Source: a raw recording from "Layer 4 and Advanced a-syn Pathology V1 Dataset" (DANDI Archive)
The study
Alpha-synuclein preformed fibrils, which seed Lewy-like aggregates, were injected into mouse primary visual cortex (V1), and neuronal calcium was imaged there in living mice, in layer 4 at 3-6 months after injection and, in another mouse line, at 11-13 months.

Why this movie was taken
It is one of many recordings collected to follow V1 activity; nobody chose it for what it shows, and it may be uneventful. It is a spontaneous activity run in live Scnn1a-Cre:GCaMP8s mouse 1095, 3 months after injection; the file does not say whether fibrils or control were given. Two-photon imaging of GCaMP8s, mainly in layer 4 excitatory neurons; it brightens when they fire and does not label aggregates. Left: fluorescence, fixed contrast. Right: rise above each pixel's 30th percentile in this clip, black 0% to white +26%; fine speckle is noise, embossed edges are tissue motion. The clip is 150 frames, 0 to 59.6 s, each averaging 4 raw frames (10 Hz), from raw frames 1719-2318 of 3000, so brief events are blurred. Frames were rigidly aligned and smoothed; bleaching was not corrected. Depth and scale are not recorded; the view may be rotated or mirrored.

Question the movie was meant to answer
What spontaneous calcium activity, if any, do the labelled V1 neurons show during this minute, and where and when?

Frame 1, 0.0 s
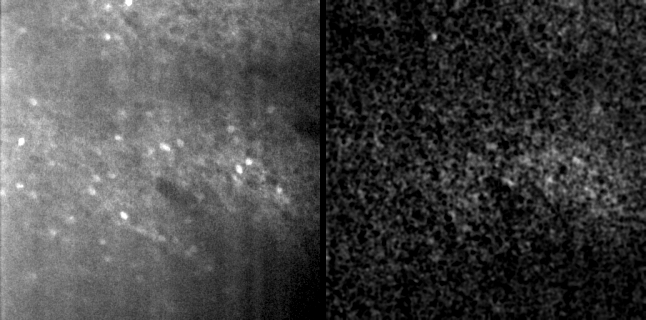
The labelled cells here are mainly layer 4 excitatory neurons of V1, which normally receive visual input from the thalamus, excite one another locally and pass activity on to the upper layers, while inhibitory interneurons, probably unlabelled, restrain them. When a neuron fires, calcium enters through voltage-gated channels and GCaMP8s brightens, fading over some hundreds of milliseconds; between cell bodies, the signal sums many labelled dendrites and axons, the neuropil. In this spontaneous run, firing would reflect internal drive such as arousal or network fluctuations. Seeded alpha-synuclein is thought to disturb synapses and excitability, but this animal's treatment is unknown and aggregates are invisible here.

At the start the network is mostly quiet, with one region mildly active. The neuropil around the group of bright cells beside the dark, probably vascular, shadow sits slightly above baseline, with a few faint soma-sized spots in it, and one small bright cell far from this group is also weakly raised. Such diffuse elevation suggests low-level shared activity, perhaps the tail of an event before the clip, although a small focal shift could mimic it. The steadily bright somata are not necessarily firing, because high expression or resting calcium also makes them bright.

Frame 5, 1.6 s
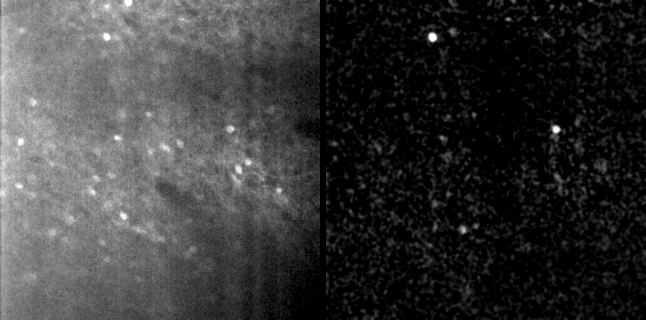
Individual layer 4 neurons are now firing in sparse, staggered bursts while the shared background first peaks and then drops. One soma just outside the bright cluster rises sharply by 0.4 s, fades over the next 0.8 s, then brightens again at 1.6 s, which suggests a second burst before its calcium had cleared. The distant cell noted as weakly raised also strengthens, dips and peaks at 1.6 s, so it is a genuinely active neuron. Near it, another cell flares at 0.8 s and is almost gone by 1.6 s, a decay that fits GCaMP8s after firing stops. A few scattered somata also brighten around 0.8 s, suggesting a loose, brief co-activation.

The background is highest at 0.8 s, together with those somata, and falls by about 4% across the field by 1.2 s. It therefore rose again rather than simply fading, which weakens my reading of a tail from an earlier event. A brief common input is one explanation, but the tissue also shifts slightly at 0.8 to 1.2 s, and weak paired light-dark edges in the cluster look like motion, unlike the compact somatic signals.

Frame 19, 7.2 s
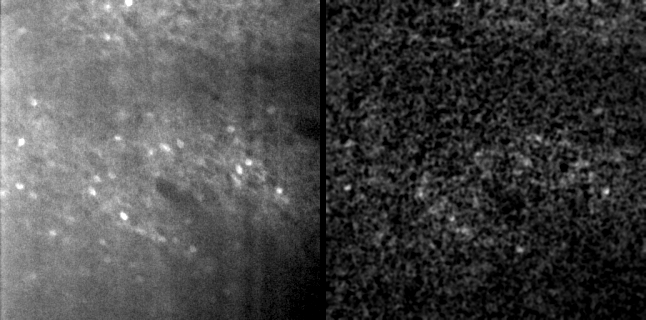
The layer 4 network keeps firing sparsely, with activity passing from one neuron to another rather than the whole population bursting. The distant active cell peaks at 2.0 s, holds around two-thirds of that level to 3.6 s and stays weakly raised until 5.2 s. GCaMP8s falls by half in about 0.14 s in V1 layer 2/3 cells (PMC10060165), so this neuron probably kept firing at a declining rate. The soma beside the bright cluster drops sharply by 2.0 s, so its second burst was short. Other neurons take brief turns: two on the far side of the vascular shadow from the cluster at 2.4 s, one between that shadow and the cluster at 3.6 s, a small cell just beyond the cluster from 4.4 to 5.2 s, and two others near the cluster's far end at 5.6 s.

The background rises at 2.4 s, almost vanishes at 4.4 s, is faintly raised around the cluster at 5.2 s, and rises widely again by 7.2 s with only weak somatic spots. Shared neuropil input could cause this even where cell bodies are few, because neuropil activity in V1 is coherent over at least 200 µm (PMC5519560). Axial movement or a brightness change in the imaging is also possible.

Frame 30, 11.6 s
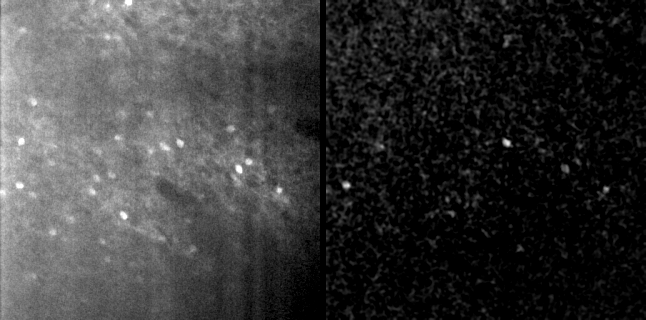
One neuron near the vascular shadow, outside the bright cluster, now dominates, firing in repeated bursts while most labelled cells stay quiet. Its GCaMP8s signal is weak at 8.0 s, strong at 8.8 and 9.6 s, lower at 10.0 s, strong again at 10.8 s and fading by 11.6 s. The rebound indicates renewed calcium entry rather than one slow decay, probably from repeated synaptic excitation or high intrinsic excitability.

Its activity is not simply shared: a neighbouring soma is active only at 8.0 s, and a distant cell flares at 8.8 s and is gone by 9.6 s. Just beyond the cluster, signal recurs at 8.0, 9.6 and 10.8 s, but its changing shape suggests some tissue motion mixed with firing.

The background jumps up between 9.6 and 10.0 s, even in cell-poor areas, and is low again by 11.6 s. The dominant neuron does not follow it, being brighter at 9.6 than at 10.0 s, so the background's swings cannot explain its bursts. Whether they reflect neuropil activity or axial movement remains open.

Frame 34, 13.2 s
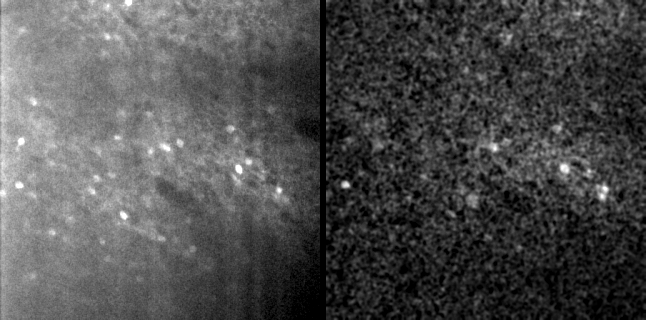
Firing passes from the dominant neuron near the vascular shadow to other layer 4 cells, ending in a loose co-activation around the bright cluster. The dominant cell's GCaMP8s signal falls sharply by 12.0 s and is almost gone by 12.4 s, so its burst series has probably ended. A neighbouring soma flares at 12.4 s, and another beside it is active by 13.2 s. The brightest cluster neuron, near baseline at 12.0 s, rises by 12.4 s and stays raised through 13.2 s, suggesting sustained or repeated firing. A cell far from the cluster remains active throughout, with a dip at 12.4 s.

Two adjoining spots just beyond the cluster are bright at 12.0 s, nearly absent at 12.4 s and bright again at 13.2 s; so rapid a loss leaves motion possible alongside firing.

By 13.2 s the background has risen widely but most clearly around the cluster. This local excess favours some shared neuropil activity, probably recurrent or common input, although axial movement could explain the broader rise.

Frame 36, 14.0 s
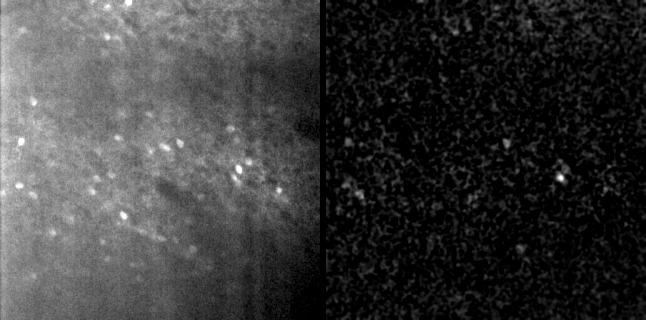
The loose co-activation around the cluster breaks up, leaving one compact focus beside its brightest neuron as the best candidate for continued firing. That neuron's GCaMP8s signal, a single spot at 13.2 s, becomes two adjoining spots at 13.6 s, and by 14.0 s only the one on its flank stays strong. A small soma lies there in the fluorescence, so a neighbour has probably fired, perhaps through shared excitation. A slight displacement of the very bright cell could mimic this, though, and the tissue evidently moves at 13.6 s.

The far cell that was active at 13.2 s fades by 13.6 s and is lost by 14.0 s, as are the two spots beyond the cluster. Two other somata, one between shadow and cluster and one far from it, are weakly raised at 14.0 s.

The background falls about 5% across the whole field within 0.4 s, including cell-poor areas. It follows visible motion, but the level was just as high at 13.2 s, before the tissue moved. Since GCaMP8s can fade within this time (PMC10060165) and neuropil activity need not follow cell bodies, a loss of shared input remains as possible as axial movement.

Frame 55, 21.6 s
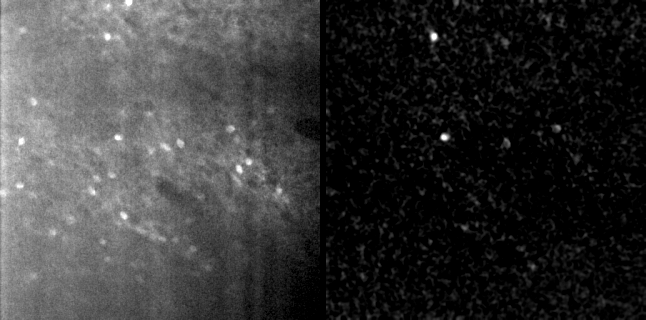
The layer 4 network quietens after the loose co-activation, then a few separate neurons take over with no population-wide burst. The focus beside the brightest cluster neuron has mostly faded by 15.2 s and is gone by 16.4 s. That cluster neuron brightens at 15.6 s, when the tissue shifts slightly, and weakly again around 19.2 s, then is lost by 20.4 s; these returns are brief and partly uncertain.

The distant neuron that was active in the first seconds fires again. It is weakly raised from 15.2 s, dips at 16.8 and 18.8 s, and then stays raised from 19.2 to 21.6 s. GCaMP8s would not hold one burst's signal that long, so it fired in separate bouts and then repeatedly. A second soma, between it and the vascular shadow, flares strongly at 18.0 s, fades over the next 0.8 s, and flares again at 21.2 and 21.6 s. Both also brighten in raw fluorescence as isolated spots, so firing is the likeliest cause. Their shared peak may be coincidence, since the second cell's first flare came while the distant one was only moderately raised.

Two fainter, partly crescent-shaped somata at 21.6 s are less certain, and the cause of the diffuse rise near 20.8 s is unclear.

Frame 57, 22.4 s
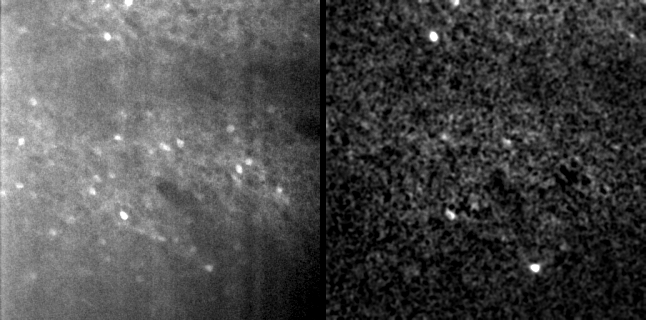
Firing moves on to another layer 4 neuron while the far, persistently active soma keeps going. That soma stays strong through 22.4 s, longer than one burst's GCaMP8s signal should last, which supports repeated firing. Its partner at 21.6 s loses most of its signal by 22.0 s and stays weak, so their shared peak did not become sustained joint activity. Meanwhile a soma on the opposite side of the vascular shadow from the far neuron builds from barely raised at 21.6 s to about 60% above its baseline at 22.4 s. It also stands out newly in raw fluorescence, so calcium is probably accumulating over successive spikes.

A bright cell nearer the shadow also rises by 22.4 s, but a dark flank leaves motion mixed with possible firing. The two faint crescent-shaped somata vanish by 22.0 s, and only one weakly returns.

The background climbs across the whole field, even where cells are sparse, while patches of the cluster darken. The patches suggest some displacement, but the tissue as a whole has not shifted sideways since 21.6 s, and coherent neuropil activity would also reach cell-poor areas, so the cause of the rise stays open.

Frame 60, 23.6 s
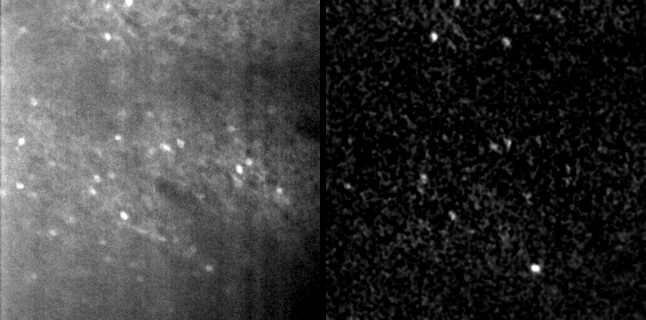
Two neurons on opposite sides of the vascular shadow hold the activity, while most of the labelled layer 4 population stays quiet. The newly recruited soma peaks at 22.8 s, about 64% above its baseline, and then declines to about 46% by 23.6 s. It stays near full brightness in the activity view only because so large a signal exceeds that view's range. The fall is still slower than GCaMP8s alone, which halves in about 0.14 s in V1 layer 2/3 cells (PMC10060165), so the neuron probably keeps firing at a falling rate, unless its calcium clears unusually slowly. The far neuron stays strong at 22.8 s, then weakens from 23.2 s, suggesting its long run of firing is slowing.

The background declines from 22.4 to 23.6 s, even where cells are sparse, yet both somata outlast it, so their signals are not simply part of that swing. So gradual a fall fits waning neuropil activity as well as movement.

Other signals are weak. A bright cell between the far neuron and the shadow flickers up at 23.2 s and is gone by 23.6 s, and two neighbouring somata glow faintly with changing shapes, so motion may contribute. A new spot near the far neuron at 23.6 s may be a dim cell beginning to fire.

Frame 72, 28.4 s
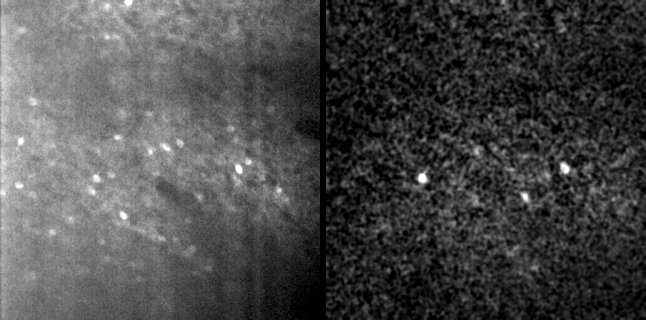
Firing passes through a series of separate layer 4 neurons and ends with three active at once. The two earlier leaders stop: the far neuron is nearly at baseline by 24.8 s, and the recruited soma declines steadily, with a small rebound at 25.6 s, to a weak trace by 26.8 s. A cell near the shadow and one between shadow and cluster brighten briefly at 24.0 and 24.4 s. The unclear spot near the far neuron is gone by 24.4 s.

After the lull at 25.2 s, the soma across the vascular shadow that flared at 18.0 and 21.2 s fires again. It is already strong at 25.6 s, dips at 26.4 s, is strongest at 26.8 and 27.2 s and is lost by 28.4 s, probably two bursts. A small cell near the formerly recruited soma is active from 26.8 to 27.6 s.

At 28.0 s another soma across the shadow and the brightest cluster neuron rise, and by 28.4 s both are strong together with a cell between shadow and cluster. Common input could link them, but chance overlap is possible. The first also brightens clearly in raw fluorescence; the cluster neuron is less certain, because it is so bright that a small displacement could alter its signal and the background is rising field-wide.

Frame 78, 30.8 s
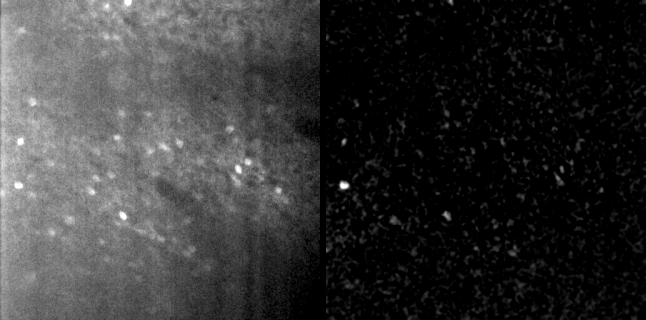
The three-neuron co-activation wanes, and firing continues in single layer 4 neurons. By 28.8 s the cluster neuron has lost most of its signal and the other two roughly a third to a half, and they fade on through about 30 s; such losses are ordinary for GCaMP8s once a short burst ends. Several distant somata brighten faintly at the same moment, which may be weak firing or a small focal shift. The neuron near the vascular shadow that dominated earlier, between 8.8 and 11.6 s, fires again: it emerges at 28.8 s, peaks at 29.2 s and fades until it is lost at 30.4 s, fitting a short burst followed by calcium clearance.

At 30.4 s the background stays raised around the cluster but ends at a straight boundary across the tissue. A brightness change partway through scanning explains this better than local neuropil activity, so the small focus within it is uncertain. By 30.8 s the background collapses everywhere and the tissue shifts sideways, so movement or another imaging change probably contributes. Yet one soma far from the cluster, the one active around 12 to 13 s, becomes strong, in raw fluorescence too, and is therefore probably firing. Fainter spots on other bright somata remain doubtful.

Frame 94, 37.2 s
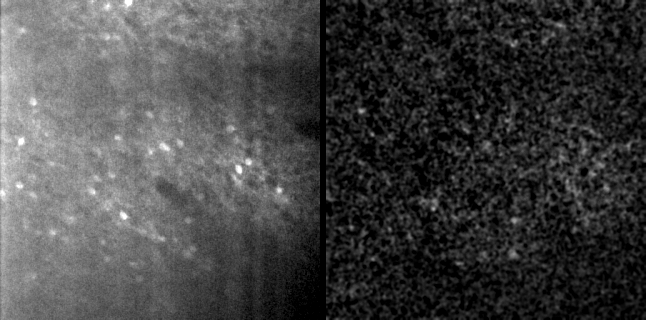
After a lull, layer 4 firing returns as a brief scatter of active neurons, then narrows to one soma near the vascular shadow. The far soma that was strong at 30.8 s is nearly at baseline by 32.0 s, so its burst was short, and through 32.8 s no cell stands out strongly. At 33.6 s six or seven separated somata rise together, some still moderately raised at 34.0 s. This suggests common excitation, though chance overlap remains possible; the tissue is fairly steady then. Most are lost by 35.2 s, when one bright cluster neuron flares, in raw fluorescence too. It is weak by 35.6 s and near baseline by 36.0 s, fitting a short burst.

The small soma near the shadow is the strongest of the group at 33.6 s, falls by about half by 34.8 s, and then stays raised with a clear rebound at 36.4 s, which implies renewed calcium entry and repeated firing. It persists at 36.0 s although the background has collapsed, so that swing does not explain it.

By 37.2 s the background rises widely, most clearly around the cluster, without strong somatic firing there. Coherent neuropil input and axial movement both remain possible.

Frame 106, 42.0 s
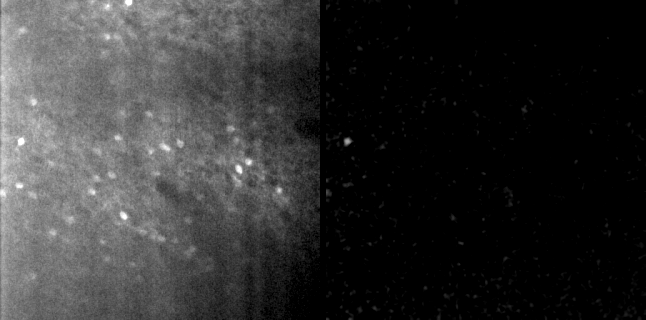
The layer 4 network enters one of its busier spells, with overlapping bursts among scattered neurons before activity narrows to one far soma. At 38.0 s three separated somata flare. The one across the vascular shadow that fired at 25.6 to 27.6 s stays strong at 38.4 s, dips at 38.8 s, flares again at 39.2 s and is weak by 39.6 s, so it fired at least twice. The cluster one vanishes by 38.8 s beside streaked edges, so movement may contribute.

By 38.8 s other cells join: the long-active far neuron near the upper tissue edge, the earlier dominant neuron near the shadow and the soma just outside the cluster. At 39.2 s the last two, the cell across the shadow and the brightest cell near it are all strong and compact while the tissue is steady, a clear co-activation of four neurons. The outside soma, brighter in raw fluorescence too, fades briefly at 40.0 s and is raised again at 40.4 s. Beside the shadow cell, a neighbour gains signal as it fades, possibly through local excitation.

A different far soma, near the one that flared at 30.8 s, strengthens by 41.2 s and still stands out at 42.0 s, after the background has fallen field-wide. It is therefore probably firing; the cause of the fall is unresolved, and it may hide weaker activity elsewhere.

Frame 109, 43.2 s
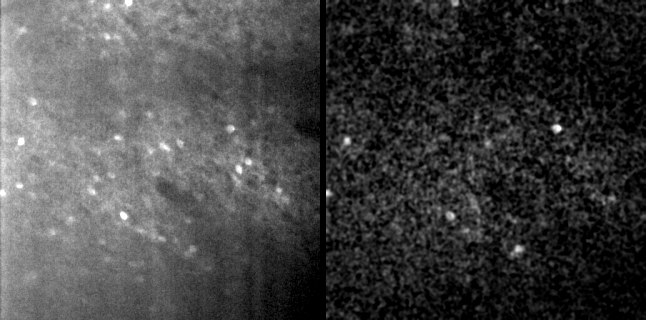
The far soma fires again while other layer 4 neurons take short turns, and by 43.2 s activity has spread to several separated cells. That soma's GCaMP8s signal dips at 42.4 s but recovers by 42.8 s and holds to 43.2 s. The rebound implies renewed calcium entry and strengthens my earlier reading of firing. A soma at the nearby tissue edge also rises by 42.8 s.

In the cluster, the bright neighbour of its brightest neuron flares at 42.4 s, is weak at 42.8 s and lost by 43.2 s, fitting a short burst.

By 43.2 s a soma at the cluster's margin rises abruptly, standing out in raw fluorescence too, so it has very probably fired. A dimmer soma at the end of the cell row beyond the vascular shadow also brightens. A bright cell in that row is less certain, because the shadow darkens and gains a faint edge as the background rises field-wide. Common input may link these cells, but movement probably contributes to the diffuse rise.

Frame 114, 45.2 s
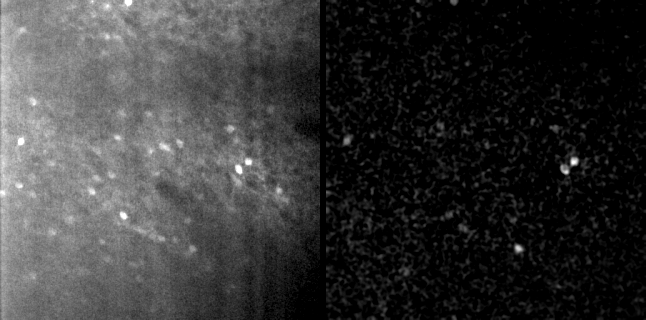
One layer 4 neuron at the end of the row beyond the vascular shadow now carries the most sustained activity, until two neighbouring cluster neurons join in. The row-end soma stays compact and strong from 43.6 to 44.8 s and weakens only slightly by 45.2 s. One short burst should have faded sooner with GCaMP8s, so it probably kept firing.

The cluster-margin soma loses its signal by 43.6 s, returns moderately at 44.8 s and is almost gone at 45.2 s, suggesting two short bursts. The far soma also drops out at 43.6 s, then rebuilds to 44.8 s. Because both vanish together so quickly, a focal shift may have exaggerated their losses.

By 45.2 s the brightest cluster neuron and its neighbour flare, brighter in raw fluorescence too, while the background collapses field-wide. Shared local input or mutual excitation could link them. The neighbour's compact signal is convincing; the brightest neuron's crescent shape suggests some displacement mixed with firing.

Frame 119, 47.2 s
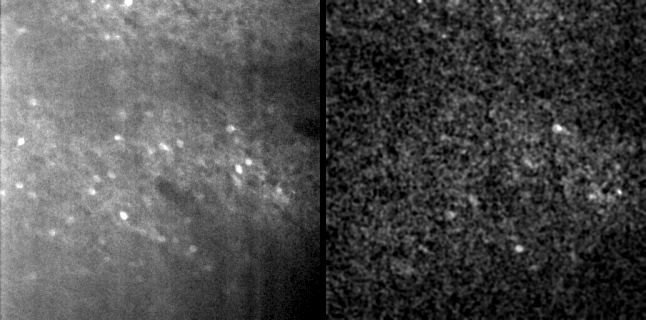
The paired activity in the cluster separates, and firing moves back to the row-end neuron and a soma just outside the cluster. The brightest cluster neuron fades by 45.6 s and is almost lost by 46.0 s, while its neighbour dips and rebounds to a compact, strong signal. The neighbour therefore probably fired again alone, weakening the case for tight coupling. Its loss by 46.4 s is about what GCaMP8s allows after a short burst, since in V1 layer 2/3 cells the signal halves in roughly 0.14 s (PMC10060165).

The row-end soma is lost by 46.4 s even though the background has risen, then returns strongly at 46.8 s and partly fades by 47.2 s, suggesting a pause and a new burst. The soma outside the cluster, the same one that fired at its margin at 43.2 and 44.8 s, is weak at 46.4 and 46.8 s and brightens sharply at 47.2 s, probably through firing; its short tail could be a proximal process or displacement. Small spots at the cluster's far end are less certain, as the background keeps climbing, even where cells are sparse.

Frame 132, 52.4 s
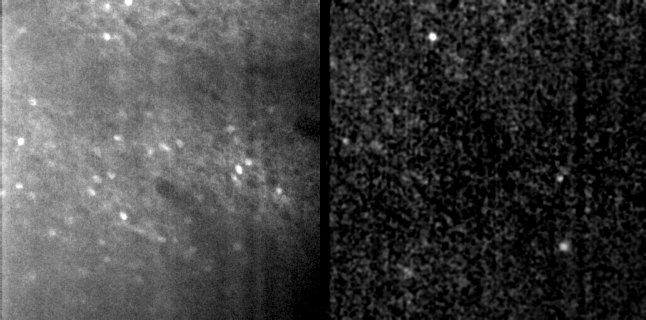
Firing begins with a scattered co-activation, then settles on a few neurons that stay active for seconds. At 47.6 s about five separated somata stand out together: the row-end cell, the bright cell near the vascular shadow, the soma outside the cluster and two across the shadow. The tissue is steady then, so firing is likely; common input or chance overlap could align them. The outside-cluster soma fades by 48.0 s, the row-end cell lingers weakly, and the bright shadow cell stays strong to 48.4 s and is weaker by 48.8 s.

A dim soma far from the cluster is active from 49.2 to 50.4 s, in raw fluorescence too. The far soma active around 42 s is raised from 48.4 to 51.2 s, though the tissue shifts during this time and may add to its signal. The upper-edge soma, the same far neuron active from 15 to 24 s, appears at 49.6 s, fades, and is strongest from 51.6 to 52.4 s, which indicates repeated firing. By 52.0 s a dim soma in the cell-poor area beyond the cluster also lights up.

The brightest cluster neuron is less certain: its signal has a dark flank from 48.8 s and narrows to a crescent by 50.8 s, when the bright shadow cell does the same, indicating displacement. The small neighbour beside it at 51.6 s may have fired briefly.

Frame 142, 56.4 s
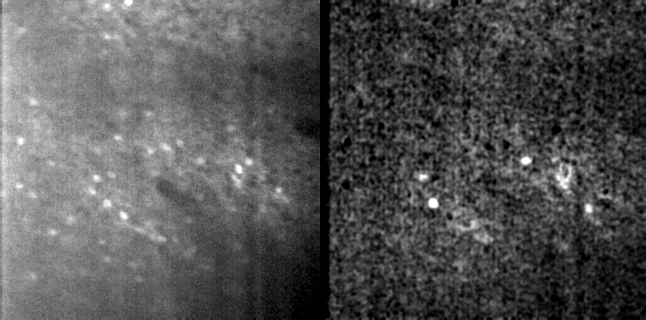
Layer 4 firing moves from a small group at the upper tissue edge to a neuron between the vascular shadow and the cluster, which gives the largest transient so far. The previous upper-edge soma and the one beyond the cluster have largely faded by 53.2 s, while three other upper-edge cells rise together at 52.8 s, peak around 53.2 to 53.6 s and are weak by 54.4 s. Their proximity and shared timing suggest common input, though chance remains possible.

The neuron between shadow and cluster appears at 53.6 s, peaks at 54.0 s about 74% above its baseline, and declines to roughly 20% by 56.4 s. The fall takes about 1.4 s to halve, with a pause at 55.2 s, much slower than GCaMP8s in other V1 cells (PMC10060165). A strong burst was therefore probably followed by further, waning spikes, although slow calcium clearance would look similar.

A small cell far below the shadow is active from 55.2 s, and several other small cells brighten at 56.0 s; slight displacement makes some of these uncertain. By 56.4 s a neighbour of the bright shadow cell lights up sharply in both views, very probably through firing. The brightest cluster neuron is surrounded by a hollow ring as the background rises field-wide, so displacement explains that signal better.

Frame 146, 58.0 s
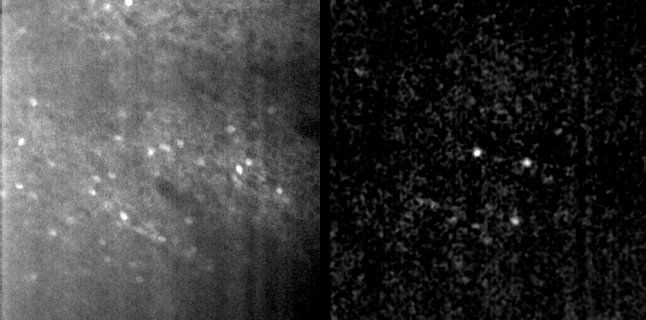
The neuron between the vascular shadow and the cluster keeps firing while its companion of a moment ago falls silent and two new layer 4 neurons join in. Its GCaMP8s signal weakens at 57.2 s but rebounds by 57.6 s and holds to 58.0 s, extending its activity beyond 4 s. This favours repeated calcium entry, although some displacement may have deepened the dip. The neighbour of the bright shadow cell stays strong to 56.8 s, fades at 57.2 s and is nearly gone by 57.6 s, fitting a short burst followed by calcium clearance.

Two somata on opposite sides of the shadow appear weakly at 57.6 s and are compact and clear by 58.0 s, standing out in raw fluorescence too. All three stand out as the background collapses field-wide, so firing is very likely; shared input could link the newcomers, but two cells prove little.

The ring around the brightest cluster neuron breaks up by 57.2 s, and dark-flanked streaks along the row beyond the shadow still indicate tissue movement.

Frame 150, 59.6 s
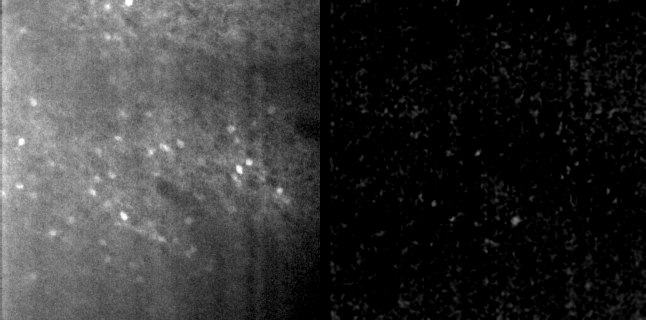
The layer 4 network winds down to near-quiet as its three active neurons fade and only brief or weak replacements follow. The neuron between the vascular shadow and the cluster loses GCaMP8s signal steadily, is weak by 58.8 s and near baseline by 59.2 s, ending a run of about 5 s. One newcomer drops sharply by 58.4 s and then holds a lower level to 59.2 s, perhaps through a few further spikes. The bright neighbour in the cluster flares only at 58.4 s. The neighbour of the bright shadow cell, silent since 57.6 s, returns modestly from 58.4 to 59.2 s. At 58.8 s the bright shadow cell and a soma at the cluster's upper margin rise; the latter's ring shape fits nucleus-excluded GCaMP8s, or a slight focal shift.

By 59.6 s the background is low across the field, which may hide weak firing, yet the other newcomer, below the shadow, still shows faintly.

Over the minute, the neurons showed sparse, staggered bursts, with the same few cells returning several times. Small co-activations occurred, but never more cells at once than independent firing would readily produce, and there was no convincing population-wide event. Nothing here identifies an alpha-synuclein effect.

